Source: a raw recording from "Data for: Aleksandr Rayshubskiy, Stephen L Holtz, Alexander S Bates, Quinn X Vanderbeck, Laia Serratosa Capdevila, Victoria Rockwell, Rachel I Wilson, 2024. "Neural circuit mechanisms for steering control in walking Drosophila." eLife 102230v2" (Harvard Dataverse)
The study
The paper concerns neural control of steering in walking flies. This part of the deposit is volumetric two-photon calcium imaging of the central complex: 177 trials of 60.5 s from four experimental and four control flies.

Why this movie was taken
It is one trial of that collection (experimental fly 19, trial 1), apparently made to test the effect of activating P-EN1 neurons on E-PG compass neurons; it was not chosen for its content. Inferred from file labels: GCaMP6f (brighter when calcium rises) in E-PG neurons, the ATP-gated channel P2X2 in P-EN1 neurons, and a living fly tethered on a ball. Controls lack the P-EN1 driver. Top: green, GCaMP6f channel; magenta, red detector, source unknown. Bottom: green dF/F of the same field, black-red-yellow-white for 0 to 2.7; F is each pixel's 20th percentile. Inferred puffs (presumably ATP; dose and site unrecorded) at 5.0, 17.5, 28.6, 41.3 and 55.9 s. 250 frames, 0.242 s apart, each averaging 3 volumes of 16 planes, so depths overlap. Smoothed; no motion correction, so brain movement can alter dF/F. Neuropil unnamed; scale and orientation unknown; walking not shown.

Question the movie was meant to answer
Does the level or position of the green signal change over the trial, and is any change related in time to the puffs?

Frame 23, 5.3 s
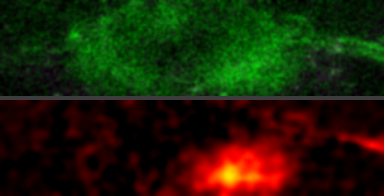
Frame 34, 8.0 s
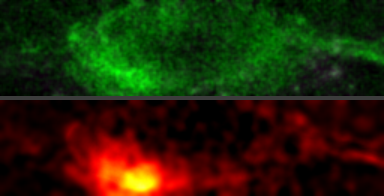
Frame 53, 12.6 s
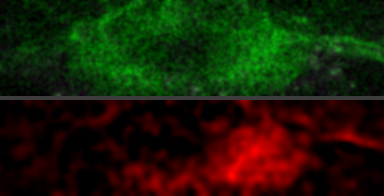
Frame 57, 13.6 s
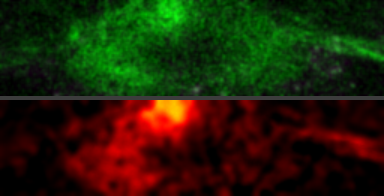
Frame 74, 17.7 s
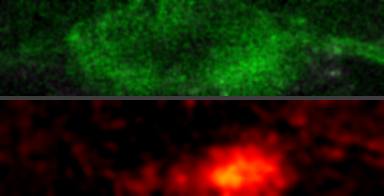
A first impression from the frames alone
P-EN1 drive captures the E-PG bump most strongly when the ring is weakly committed, and least when a bump is already established. Seen: before puffs 1 and 2 the ring held only diffuse activity near 0.4, and both puffs were followed within about 0.3 s by a rise on the surge flank and then the largest surges (near 4 from GCaMP6f brightness). Before puff 3 it held a two-sided state near 0.6 to 0.8, and the surge reached about 2.1. Before puffs 4 and 5 a bump near 1 sat elsewhere; responses were about 2.7, reached only by 42.3 s after the top had first strengthened to about 1.5, and about 1.2 with no lasting capture. Inference: an established bump and its ring inhibition may resist an injected drive, as a ring attractor with winner-take-all competition would. The earlier notes say only that drive adds to ring state; a graded inverse dependence of response size and speed on prior commitment is more specific. Puff order is a serious confound, because P2X2 desensitisation or ATP depletion could also shrink later responses. Puff 4 exceeding puff 3 argues against a simple decline but also breaks a perfect inverse rank. Five puffs cannot settle it.

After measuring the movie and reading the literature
Strong compass bump does not block puff response
In this fly, five presumed ATP puffs, meant to excite turn-signalling neurons, gave compass-neuron responses of very different size, but across 16 puffs in four movies of three flies the size did not measurably depend on how strong the compass signal already was, so resistance of an established heading is not supported, although a modest effect is not ruled out.

The tests that would settle this (P-EN1 calcium, delivered ATP, walking, randomised puffs) cannot be run on these movies. What can be tested, whether surge size follows prior bump strength, came out against the claim, within limits.

Compass (E-PG) neurons carry a bump of activity around a ring, and P-EN1 neurons push it. The reader proposed that an established bump resists the push. The unequal responses are seen: 2.76, 2.71, 0.87, 1.80 and 0.68 dF/F at the lower-right site after puffs 1 to 5. Four of five exceed every puff-free rise at that site; puff 5, the reader's key weak case, does not (maximum 0.71), so it may be a nearly failed puff.

Prior state orders them poorly. In the second before each puff the strongest sector stood at 0.34, 0.39, 0.28, 0.39 and 0.60: puff 5 fits, puff 3 does not, and 2 and 4 had equal bumps. Using only the last frames gives rho -0.8, but puff order gives -0.9 and prior brain movement -0.8. Latency is not graded (0.27-0.46 s), and after the weak puff 3 activity stayed at the target until about 38 s.

In 11 puffs from three other movies (two flies), site response correlates +0.07 with prior bump; the slope interval (-0.36 to 0.42) excludes the main movie's -2.38. One puff carries much of this: in fly 17 the strongest bump of all, 1.55, preceded a rise of 3.84, within its neighbours' 3.71-4.44. Over all 16 puffs the correlation is -0.08 (p 0.6), but the interval allows a twofold effect either way. Whole-ring responses trend weakly in the reader's direction (none significant). The control movie shows no surge at 7 of 7 puffs.

The cause of the variation is untested. Variable effective drive, perhaps with behaviour, is my best guess at about 50%. In the main movie the two weakest responses followed 7-8 px of image movement, against 1-2 px for the others, but movement did not predict size elsewhere. Decline with puff number is possible in fly 19 (about 15%), though puff 4 exceeds puff 3. Depth movement in overlapping planes could also alter surge size.

The source paper, the nearest I opened, reports the jump, its near-fixed target, and puffs timed by hand for large jumps; trials with faded or moving bumps were discarded. I found no grading of amplitude by prior bump there. Models describe jumps and competition, so the idea is reasonable, but these 16 puffs do not support it.

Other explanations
1. Established bump resists the drive (reader), about 12%. For: puff 5; main rho -0.8 with short windows; weakly negative whole-ring correlations (none significant). Against: puff 3; 2 of 3 other movies trend the other way at the site; fly 17 trial 17 puff 3. Needs randomised puffs and P-EN1 calcium; not possible here.

2. Decline with puff number (desensitisation, depletion), about 15%. For: rho -0.9 in main; all-movie correlation -0.41 (p 0.27). Against: puff 4 exceeds puff 3; +0.40 in the other movies; fly 17 trial 30 is largest last.

3. Image artefact, about 8%. For: movement before puffs 3 and 5 and during 4 and 5; no depth correction. Against: registered and unregistered traces correlate at 0.997; saturation is at most 0.7% of pixels in main; puffs 1-2 had 2-3 px movement.

4. Angular distance, about 5%: +0.13 (p 0.66).

5. Remaining 10%: other, including ongoing motion of the bump toward the site before puff 3, or mixtures.

Confound, not a rival: the authors timed puffs by hand to maximise jumps, so prior state was not random.

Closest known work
Nearest, opened: PMC12279373 (passages), the same data: jump and near-fixed target reported; not graded by prior state. What is left as new is only a null for that grading in 16 puffs. PMC5440168 (passages opened): optogenetic P-EN activation with E-PG imaging; when present, responses did not desensitise; no bump-state analysis seen. PMC5306390 (passages opened): model in which the bump slides or jumps to a new input and chooses between competitors. PMC7419142 (passages opened): model in which global inhibition gives abrupt jumps; evoked amplitude against prior bump not tested in passages read. PMC10881397 (passages opened): ATP/P2X2 in PFL2, a different cell type. PMC12321575 (abstract only): more informative cues give a higher, narrower bump. Green et al. 2019, cited by the source for the method: not opened; the two ids I tried were not available. Kim et al. 2017 on ring-attractor competition: from memory only, a lead.

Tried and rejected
Prior commitment measured over 0.24-2 s, with and without sectors near the site, with dF/F, raw-intensity and whole-ring responses: 24 variants, pooled p 0.14-0.86, none significant. Site responses in the other movies: +0.07 to +0.32; whole ring -0.19 to -0.37. Vector strength -0.10 all, +0.13 others. Latency: pooled correlation with prior bump -0.42 (p 0.07), stronger bumps with faster rises, opposite to the claim. Red channel as proxy for the puffed dye: -0.2 to 1.3 SD, inconsistent, and correlated 0.09-0.37 with green, so unusable as dose; this means equal drive was never tested. Image movement checked on an axon-bundle landmark: vertical r 0.97, horizontal only 0.62. Control fly 03: 0.15-0.31 dF/F in single noisy sectors. Projection, averaging and excerpting: depths overlap (16 planes) and each frame averages 3 volumes, so depth movement could change a surge's size and latencies below about 0.24 s are lost; one ring edge leaves the field; each movie is one 60 s excerpt of 177 trials. Averaging is the same for every puff and would not by itself create the unequal sizes; depth movement could.

